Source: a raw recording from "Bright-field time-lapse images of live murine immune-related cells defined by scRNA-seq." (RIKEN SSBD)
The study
The depositors filmed single live mouse cells in bright field, then isolated each with an automated cell picker and profiled it by single-cell RNA sequencing, which gave its type. One set covers three cell lines (T cell, leukemia, hematopoietic progenitor), apparently imaged as a mixture (inferred from the file name); another covers primary blood CD4+ T, CD8+ T and B cells.

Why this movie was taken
It is one of many recordings in a collection linking label-free images to sequenced cell type, and was not chosen for any event. This cell was typed as the leukemia line. Greyscale transmitted light, Nikon Ti2-E, 20x objective, one focal plane; brightness is optical contrast and depends on focus, not a reporter. 30 frames, 1 min apart, 0 to 29 min. The field is 32 x 32 µm, enlarged 4x from 100 x 100 px (0.08 µm per pixel as shown), with fixed contrast and no frames dropped or averaged. The crop appears re-centred on the cell in each frame (inferred), so travel across the dish cannot be read. No treatment or control is recorded; medium, temperature and substrate are unknown.

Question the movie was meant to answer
What do this cell's outline, size and internal texture look like in bright field over 29 min, and do they change?

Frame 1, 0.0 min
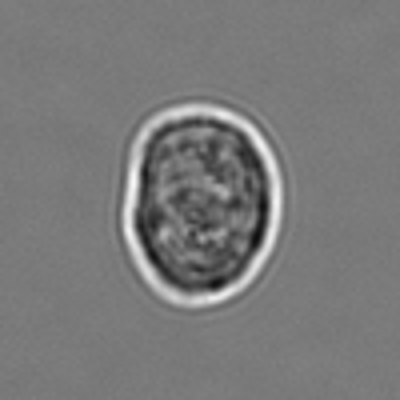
This is a single living mouse leukemia-line cell, later isolated and typed by RNA sequencing. Lines like this usually grow loosely attached or in suspension. A thin actomyosin cortex under the plasma membrane sets the cell's shape: its tension pulls the cell toward a sphere, while local actin assembly or weakening of the cortex pushes out ruffles or blebs. Inside, a large nucleus typically fills most of the volume, and mitochondria and vesicles crowd into the remaining cytoplasm. With no label, contrast comes from refractive index and focus. The recording asks whether this cell's outline, size and texture hold steady or change over 29 min.

The cell now looks intact and probably viable, with a continuous, sharply refracting edge and no blebs, swelling or debris. It is an ovoid of roughly 12 by 16 µm including the bright rim, so cortical tension is not rounding it fully. One flank is slightly flattened and indented, which may reflect uneven cortical tension, weak polarity or contact with the substrate. No matching indentation faces it, so a division furrow is not supported. The mottled interior fits dense organelles and chromatin, but no nuclear boundary can be assigned with confidence, and a single frame cannot show movement.

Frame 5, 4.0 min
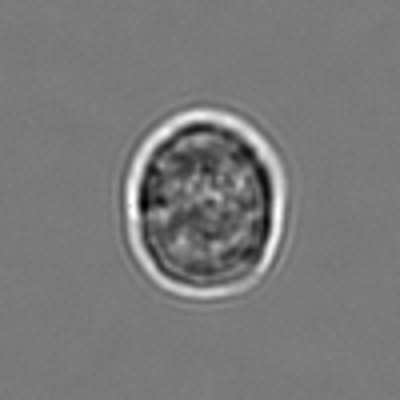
The leukemia cell is remodelling its surface gently and becoming slightly rounder. Its long axis shortens from about 16.4 to 15.2 µm, about half of it in the last minute, while its width stays near 12.7 µm. Projected area falls by nearly 7%, most of it in that same minute. Cortical actomyosin is probably drawing in the ends, with the displaced volume going into cell height. Rounding of a constant-volume ovoid would account for only part of a fall this size, so tilting or extra height probably adds to it; with height unseen, this is not evidence of volume loss.

The indented flank smooths out, slopes inward again at 3 min and is convex by 4 min. That reversibility suggests shifting cortical tension or a turning cell rather than stable polarity, and it further weakens the case for a furrow.

Inside, the texture rearranges every minute, and a darker patch about 3 µm across near the middle at 2 min does not persist. Organelles are probably moving by motor transport and cytoplasmic stirring, though rolling or focus drift could contribute. No bleb forms. At 4 min a short stretch of edge beside one end fades and blunts into a low corner, as if the cell surface there thins or tilts out of focus; elsewhere the edge is sharp, consistent with a viable cell.

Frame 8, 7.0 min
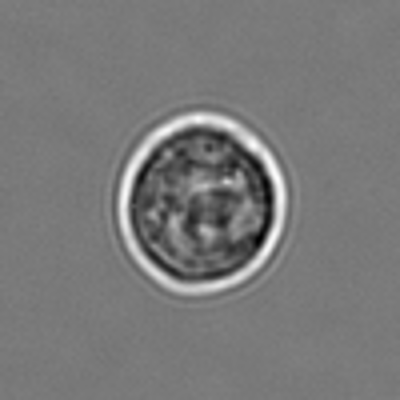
The leukemia cell keeps rounding, but now it widens as it shortens: its long axis falls from about 15.2 to 14.7 µm while its width grows from 12.7 to 13.4 µm. Most of this happens by 5 min. Projected area falls by only about 2%, which fits a cortex redistributing a nearly constant volume better than swelling or marked shrinkage, although height is unseen and a turning cell could contribute.

The cortex is not relaxing evenly toward a sphere. One end narrows very slightly at 6 min, and by 7 min the opposite end carries a slight corner. Cortical tension probably varies around the cell, with no lasting front or rear.

A darker central region, patchy at 6 min and about 3 to 4 µm across at 7 min, could be nuclear material, including a nucleolus, or organelles shifting into focus. Neither a chromosome plate nor a furrow is recognizable, so rounding alone does not indicate mitosis. The edge remains free of blebs.

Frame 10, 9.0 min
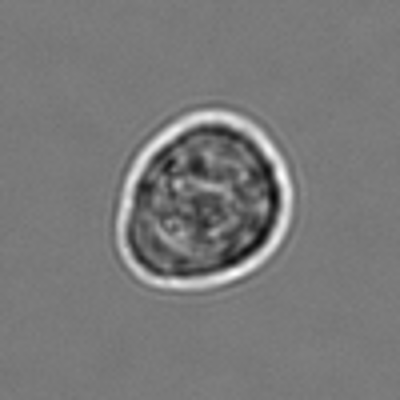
The leukemia cell has stopped rounding and is now breaking symmetry. It relaxes to a nearly smooth, round outline at 8 min, erasing the corner seen at 7 min. By 9 min it pushes out a broad lobe on the side near that former corner, stretching to roughly 15 by 13 µm along a new oblique axis while the neighbouring flanks flatten. Projected area changes little, so cytoplasm is probably being redistributed rather than gained. Local cortical weakening under internal pressure, or actin assembly pushing the membrane, could each do this within a minute; a turning cell could also expose an existing bulge.

The lobe looks smoother than the rest of the cell and is partly bounded on its inner side by a curved line. Organelle-poor cytoplasm beside the nucleus or an organelle mass would fit, as would an old cortex left behind a broad bleb, but one frame cannot separate these. A lasting lobe would suggest polarity; quick retraction would suggest cortical fluctuation. No division furrow is evident.

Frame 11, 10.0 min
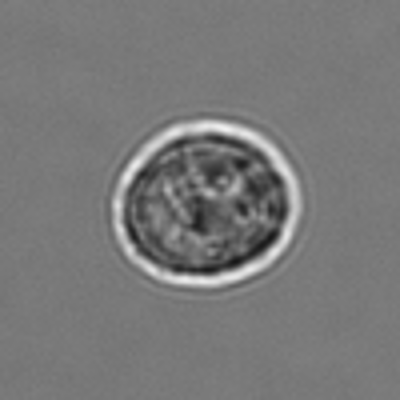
The leukemia cell has lost its broad lobe within a minute and returned to a smooth oval, without becoming round. It measures about 15 by 13.5 µm, nearly the same proportions as at 9 min, but its long axis has swung by several tens of degrees. The former lobe side is now evenly convex and its flattened neighbours have filled out. Such a short life favours a cortical fluctuation over lasting polarity: actomyosin probably pulled the bulge back while cytoplasm flowed elsewhere. A rolling cell could equally turn the bulge out of view.

The curved line behind the lobe is no longer recognizable there, so a persistent boundary such as a stable nuclear edge at that site is less likely. The internal pattern has rearranged too thoroughly to match organelles between frames, which fits turning, internal mixing or both. The edge remains unbroken, with no furrow or small blebs.

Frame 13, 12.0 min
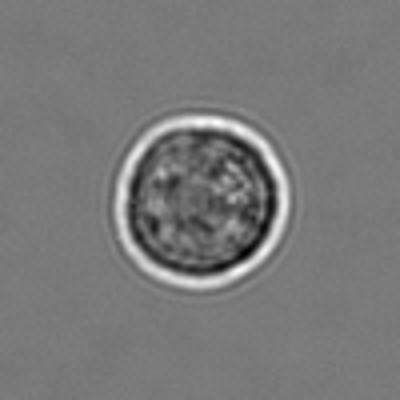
The leukemia cell rounds up again, so its cortex keeps returning to an almost spherical shape after each excursion. It goes from about 15 by 13.5 µm at 10 min, through an intermediate oval at 11 min, to about 14 µm across in every direction at 12 min. Projected area falls by only a few percent, close to measurement error, so cortical tension is probably redistributing cytoplasm, partly into unseen height, rather than the cell losing volume. An ovoid cell tipping toward end-on would look similar. Two slightly flattened stretches on one flank meet at a blunt corner, so tension may still be uneven.

A dark central patch 2 to 3 µm across at 11 min is gone at 12 min, like those at 2 and 7 min. A nucleolus or organelle cluster passing through focus could explain this recurrence. The centre now looks finer-grained, with coarser granules toward the periphery, as if a nucleus were surrounded by organelles, but no nuclear boundary is resolved. There is no furrow or chromosome plate.

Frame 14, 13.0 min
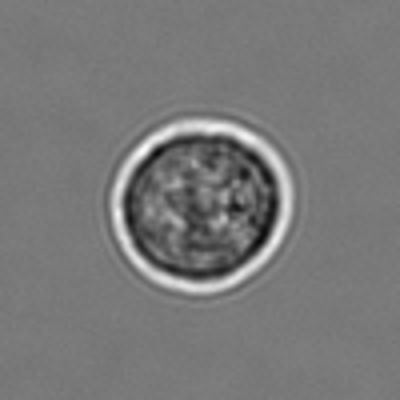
The leukemia cell stays close to round but is not settling there: it widens slightly along one axis, from about 14 to 14.6 µm, while the perpendicular width stays near 14 µm. Two opposite flanks look a little flattened. This is within the range of its earlier fluctuations and fits small, uneven shifts in cortical tension, or a slight turn, rather than a new polarity or growth.

The interior changes more than the outline. The cluster of bright granules near one flank gives way to a few compact dark spots, each just under 1 µm across. These could be vesicles, lipid droplets or mitochondria moving into a different focal position, since such granules can switch between bright and dark with depth. The fine-grained centre seen at 12 min is now coarsely mottled, which weakens its reading as a nucleus ringed by organelles. The edge remains unbroken, with no bleb or furrow.

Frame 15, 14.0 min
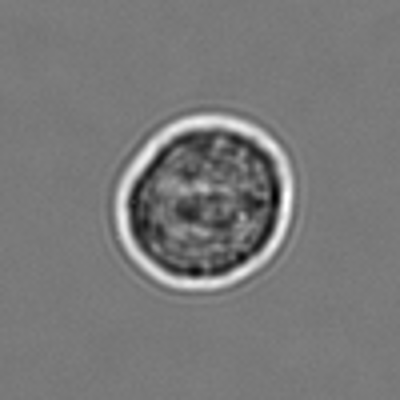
The leukemia cell leaves its near-round state again, stretching to roughly 15 by 13 µm along an oblique axis. One flank that was only slightly flattened at 13 min becomes almost straight within the minute, while the mildly flattened flank facing it barely changes. Actomyosin probably pulls harder along the straightened flank while cytoplasm moves toward the ends; a slight turn of an uneven cell could contribute, and one frame cannot tell a lasting shift in tension from a fluctuation. Facing flat flanks could precede a furrow, but neither pinches inward and no chromosome masses are recognizable, so division is not supported.

Inside, a dark patch about 2 µm across returns near the centre, beside a paler area partly ringed by dark material. Its recurrence fits a nucleolus or organelle cluster coming back into focus. Compact dark spots now sit against the cortex, probably vesicles or droplets, but they cannot be matched confidently to those at 13 min. Projected area changes little.

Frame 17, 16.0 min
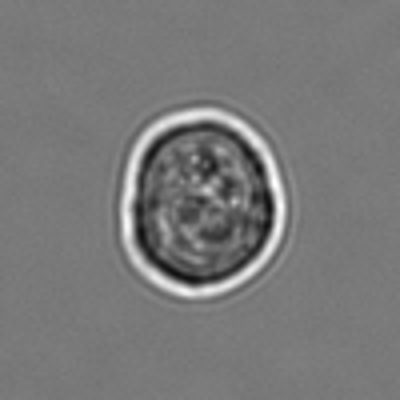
The leukemia cell stays elongated, at about 15 by 13 µm, but its long axis swings by roughly 40 to 50 degrees over two minutes. The nearly straight flank moves around the same way, dipping very faintly by 16 min, so the elongation that began at 14 min persists while changing direction. In-plane rolling could explain the outline alone. However, two dark central patches, each about 2 µm across beside a paler zone, appear in all three frames, and the line joining them turns about 20 degrees in the opposite sense. The coarse interior texture also fits best with that opposite turn and does not fit the outline's turn. If these are the same structures, the cortex is shifting its tension around an interior that moves partly independently, rather than the whole cell rotating rigidly; tilting out of the plane remains possible.

The patches' persistence for two minutes weakens the view that every central dark patch is fleeting. Nucleoli or organelle clusters remain possible, since no nuclear boundary is resolved. Toward one end, bright granules gather beside compact dark spots by 16 min, probably vesicles or mitochondria entering focus, while the spots against the cortex at 14 min are no longer distinct. The edge stays unbroken, and the dip has no deep pinch opposite it, so division is still unsupported.

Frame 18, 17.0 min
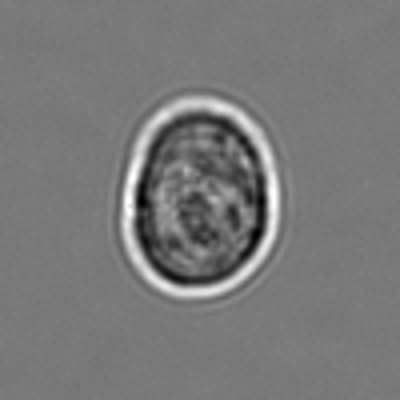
The leukemia cell stretches further along an axis that now barely turns, unlike its swing over the previous two minutes. It goes from about 15.4 by 13.2 to 16.4 by 12.7 µm, roughly as elongated as at the start, while projected area rises only about 3%, close to measurement error. Flank cortex is probably squeezing cytoplasm toward the ends, although tilt of an ovoid cell could contribute. The end that held the bright granules narrows and its rim becomes broader and softer, so that end may be extending, lifting out of focus, or both.

The granules there are no longer distinct, leaving smoother texture with faint arcs parallel to the edge; they have probably left the focal plane or dispersed. Nearer the centre, dark material still surrounds a small paler spot, now in a patchy group about 4 µm long. This may be the earlier pair of patches rearranged, but the match is uncertain. The shallow flank dip has not deepened into a furrow, and no chromosome masses are recognizable.

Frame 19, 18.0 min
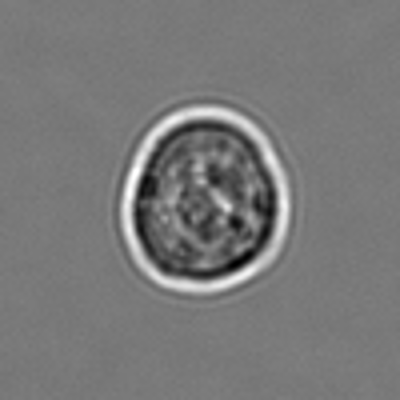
The leukemia cell draws back from its stretched state, shortening from about 16.4 to 15.0 µm while widening from 12.7 to 13.6 µm. Projected area stays within about 2%, so cortical tension is probably moving cytoplasm from the ends into the flanks, though an ovoid cell tipping could contribute. The end that narrowed at 17 min also shortens and its rim sharpens slightly, so its extension was brief. It stays the narrower end, and one flank beside it keeps a faint dip with no matching pinch opposite, so there is still no furrow.

The dark group around a paler spot stays near the centre as the outline changes, fitting a slower-moving interior. Beside it, a bright streak about 2.4 µm long appears where a fainter spot lay, with compact dark spots beside its ends. A mitochondrion, a nuclear fold or a gap between dense organelles coming into focus could explain it. A dark patch also enlarges against the opposite cortex, perhaps a vesicle or droplet.

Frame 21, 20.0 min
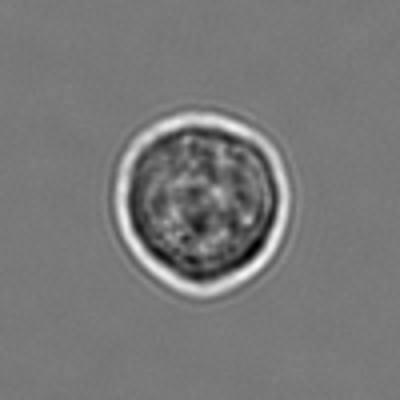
The leukemia cell reverses its asymmetry: the end that was narrower at 18 min broadens, and the opposite end draws out into a blunt point. The change passes through a nearly symmetric oval of about 15.1 by 13.1 µm at 19 min; the point and a widening to about 14.8 by 13.8 µm follow within the next minute. Projected area varies by only a few percent. Two straightened flanks now converge on the point, so cortical actomyosin is probably tightening along both while cytoplasm fills the space between; a turning, uneven cell could look similar. Neither flank pinches inward, so this is not a furrow.

The dark central group persists, roughly 3 µm across and edged by a paler arc at 19 min, then more diffuse at 20 min. The bright streak is gone by 19 min, favouring something briefly in focus over a lasting nuclear fold. Fine dark and bright granules, probably vesicles or mitochondria, now speckle the cytoplasm near the pointed end.

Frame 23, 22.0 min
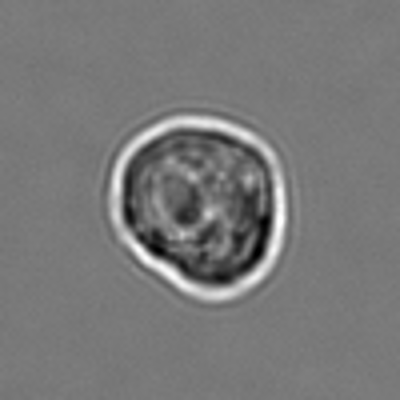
The leukemia cell pulls in its blunt point and rounds to about 14 µm across at 21 min, then breaks symmetry within the next minute, reaching roughly 15 by 13.5 µm. One of the flanks that converged on the point now dips inward, by only about 0.2 µm, and the cytoplasm beside it fills a broad, rounded lobe. Local cortical contraction probably draws in the dip while the neighbouring cortex yields, though a turning cell could bring an existing fold into view. The opposite flank is only flattened, so this is one-sided indentation rather than a division furrow.

Inside, the diffuse dark group sharpens at 21 min into a smooth oval, about 5 by 3 µm, with a pale border and faint arcs outside it. It lies close to the group seen at 19 and 20 min and its pattern resembles that group more than any earlier texture, so it may be the same structure coming into better focus. It survives the shape change to 22 min, gaining a darker spot at one end. It could be a nuclear lobe, a large nucleolus or a vacuole; it seems small for the whole nucleus, and focus could produce the border. The cell edge stays unbroken.

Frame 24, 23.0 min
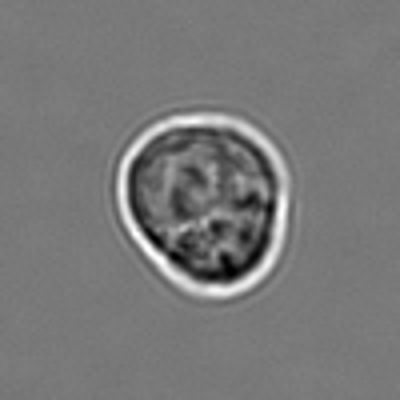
The leukemia cell relaxes its indentation within a minute: the dipped flank becomes almost straight, and the broad lobe beside it narrows into a blunt taper. Such a quick release, with no pinch on the facing flank, fits local cortical contraction easing and further weakens the case for a furrow. The flank does not bulge out again, so tension there may be only partly released. The cell stays roughly 15 by 13 µm, so cytoplasm is probably being redistributed, although a slight turn could also hide the dip.

Its interior now looks more segregated. Coarse granules and dark spots about 1 µm across, probably vesicles, droplets or mitochondria, crowd the tapered end, while the larger remainder is smoother. An irregular bright line partly separates them. The smoother region, roughly 7 to 8 µm across, could be the nucleus pushed to one side of an organelle-rich zone, but its border is incomplete. At the site of the smooth oval, two curved dark patches now surround a paler centre of about the same overall size. The same body seen at another focal level and an internal rearrangement both fit, so a nucleolus, nuclear lobe or vacuole all remain possible.

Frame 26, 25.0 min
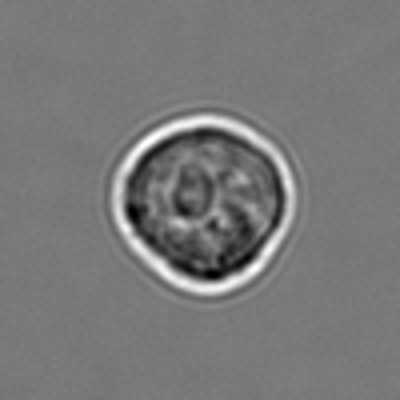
The leukemia cell rounds up while keeping its blunt, organelle-rich end. It stays near 14.8 µm along the taper but widens across it from about 13.6 to 14.7 µm, mostly in the last minute. At 24 min one flank beside the taper notches inward, by about 0.2 µm, while the other is nearly straight; by 25 min the notch has smoothed to a flattened stretch. This brief narrowing fits a local cortical contraction that relaxes, letting cytoplasm spread sideways, although turning or flattening of the cell could contribute. It does not progress as a furrow would.

Inside, the oval body last clear at 22 min reappears near the same place, about 4.5 by 3 µm with a dark rim, after being only faintly outlined at 24 min. Its pattern matches the body at 22 to 24 min better than the cell's earlier texture, so one structure passing through focus, such as a large nucleolus, nuclear lobe or vacuole, is likely. A small dark spot beside it also seems to persist. The bright line breaks into granules and fades, so it was probably aligned organelles rather than a nuclear edge.

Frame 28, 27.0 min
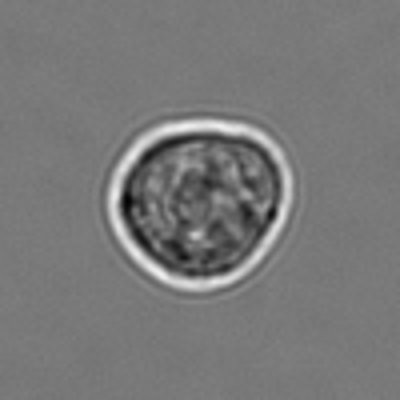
The leukemia cell flattens slightly along its taper, from about 14.5 to 13.9 µm, while staying nearly 15 µm across, so its blunt end becomes broader and less distinct. At 26 min both flanks beside that end dip shallowly; by 27 min one has smoothed and the other is nearly straight. This brief paired narrowing fits cortical contraction that relaxes within a minute. A furrow would be expected to deepen, so division remains unsupported. By 27 min the cortex opposite the blunt end has flattened, with a faint dip to one side, as uneven tension or a turning cell could produce.

The oval body stays near the same place but loses its sharp dark rim, becoming two diffuse dark bands at 26 min and a faint, patchy outline at 27 min. One structure leaving focus would fit, and the cell's rim also softens, though internal rearrangement is possible. A compact dark spot near one flank at 26 min and a bright granule toward the blunt end at 27 min are probably vesicles or droplets crossing focus.

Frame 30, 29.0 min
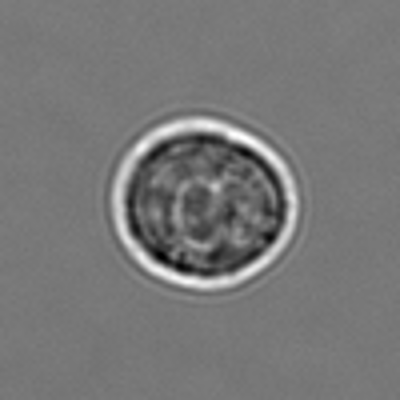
The leukemia cell squeezes its blunt end once more, then relaxes into a smooth oval. At 28 min one flank beside that end straightens, at most dipping very slightly, while the other is mildly flattened; by 29 min both are convex and the end merges into the outline. The dip opposite has faded, leaving a slightly straightened stretch. Cortical contraction probably tightened and released, though a turning cell could contribute.

An oval body regains definition: dark patches within a pale ring at 28 min, then a pale border around about 5.5 by 3.5 µm at 29 min. Its position and size resemble the body seen at 21–25 min, but its inner pattern no longer matches, so one lasting structure crossing focus is plausible rather than shown. A large nucleolus, nuclear lobe or vacuole all remain possible.

Over 29 min the cell changes from about 16.2 by 12.5 to 14.8 by 13.4 µm, ending with a projected area about 5% below its start. Part of that fall is what rounding of an ovoid of constant volume would give. It repeatedly reshapes without visible growth, small blebs or division, and no lasting polarity is established.

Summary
This leukemia cell behaves like a pressurized, nearly constant-volume body inside a contractile cortex. Actomyosin tension probably rounds it, while uneven tension or local yielding repeatedly distorts it; turning or tilting could mimic some changes. It begins ovoid at about 16.2 by 12.5 µm and rounds by 8 min, its projected area falling about 9% by 6 to 7 min, mostly by 4 min. A broad lobe appears at 9 min and is gone by 10 min. The cell is nearly circular at 12 min, elongates from 14 min, reaches its starting proportions at 17 min, then shortens. It forms a blunt point at 20 min, rounds at 21 min, and indents on one side at 22 min. From 23 to 28 min it carries a blunt end between flattened flanks, where shallow dips come and go, before a smooth oval of about 14.8 by 13.4 µm at 29 min. Organelles keep rearranging, but an oval internal body is clear from 21 min. No dip deepens into a furrow.

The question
The outline changes repeatedly between elongated (0, 17 min), nearly round (12, 21 min), lobed (9 min) and indented (22 min), usually within one or two minutes. Size in projection varies by about 9%: it is largest at 0 min, smallest at 6 to 7 min, close to its starting value again at 17 min, and 5% below it at the end. It is generally larger when the cell is more elongated, as reshaping or tilting would give, so no growth or shrinkage is evident. Texture is granular and changes almost every frame, with an oval body clearest at 21–22, 25 and 29 min. The movie answers clearly for outline and projected area, but only partly for texture, because one focal plane cannot separate organelle movement from focus or rotation. True volume, the nuclear boundary and travel are not answered. One cell cannot typify the line, and this one looks unusual: three other leukemia-line cells in the collection are elongated, with ruffled fronts and knob-like tails, while this one stays compact.

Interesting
1. An oval body, about 5 by 3 µm, lies near one site from 21 to 29 min. Its pattern links back to a dark central group at 19–20 min, and it can be followed to 26 min with moderate confidence; that the similar oval at 29 min is the same body is less certain. It could be a nucleolus, nuclear lobe or vacuole. DNA, nucleolar and endolysosomal dyes with z-stacks would distinguish these.

2. From 22 to 28 min the flanks beside the blunt end stay flattened, with dips of only 0.1 to 0.2 µm, less than one recorded pixel, that come and go within about a minute. The end and both flanks drift together by roughly 30 to 45 degrees, as a slow turn of the cell or a travelling cortical pattern would give. Granules crowd this end at 23–24 min. In polarized dendritic cells, lysosomes gather in a contractile tail, the uropod (PMC8184920), so this may be a brief, weak attempt at polarity. Confidence is low. Fast imaging of F-actin, myosin and lysosomes, with and without a photostable myosin inhibitor such as para-aminoblebbistatin (PMC4886532), would test it.

3. From 14 to 16 min the outline's long axis swings 40 to 50 degrees while two central dark patches turn about 20 degrees the other way. Cortex and interior may move partly independently. Confidence is low to moderate, because the patches may not be the same structures and out-of-plane tilt is possible. Tracking surface beads alongside a nuclear label in 3D would test this.

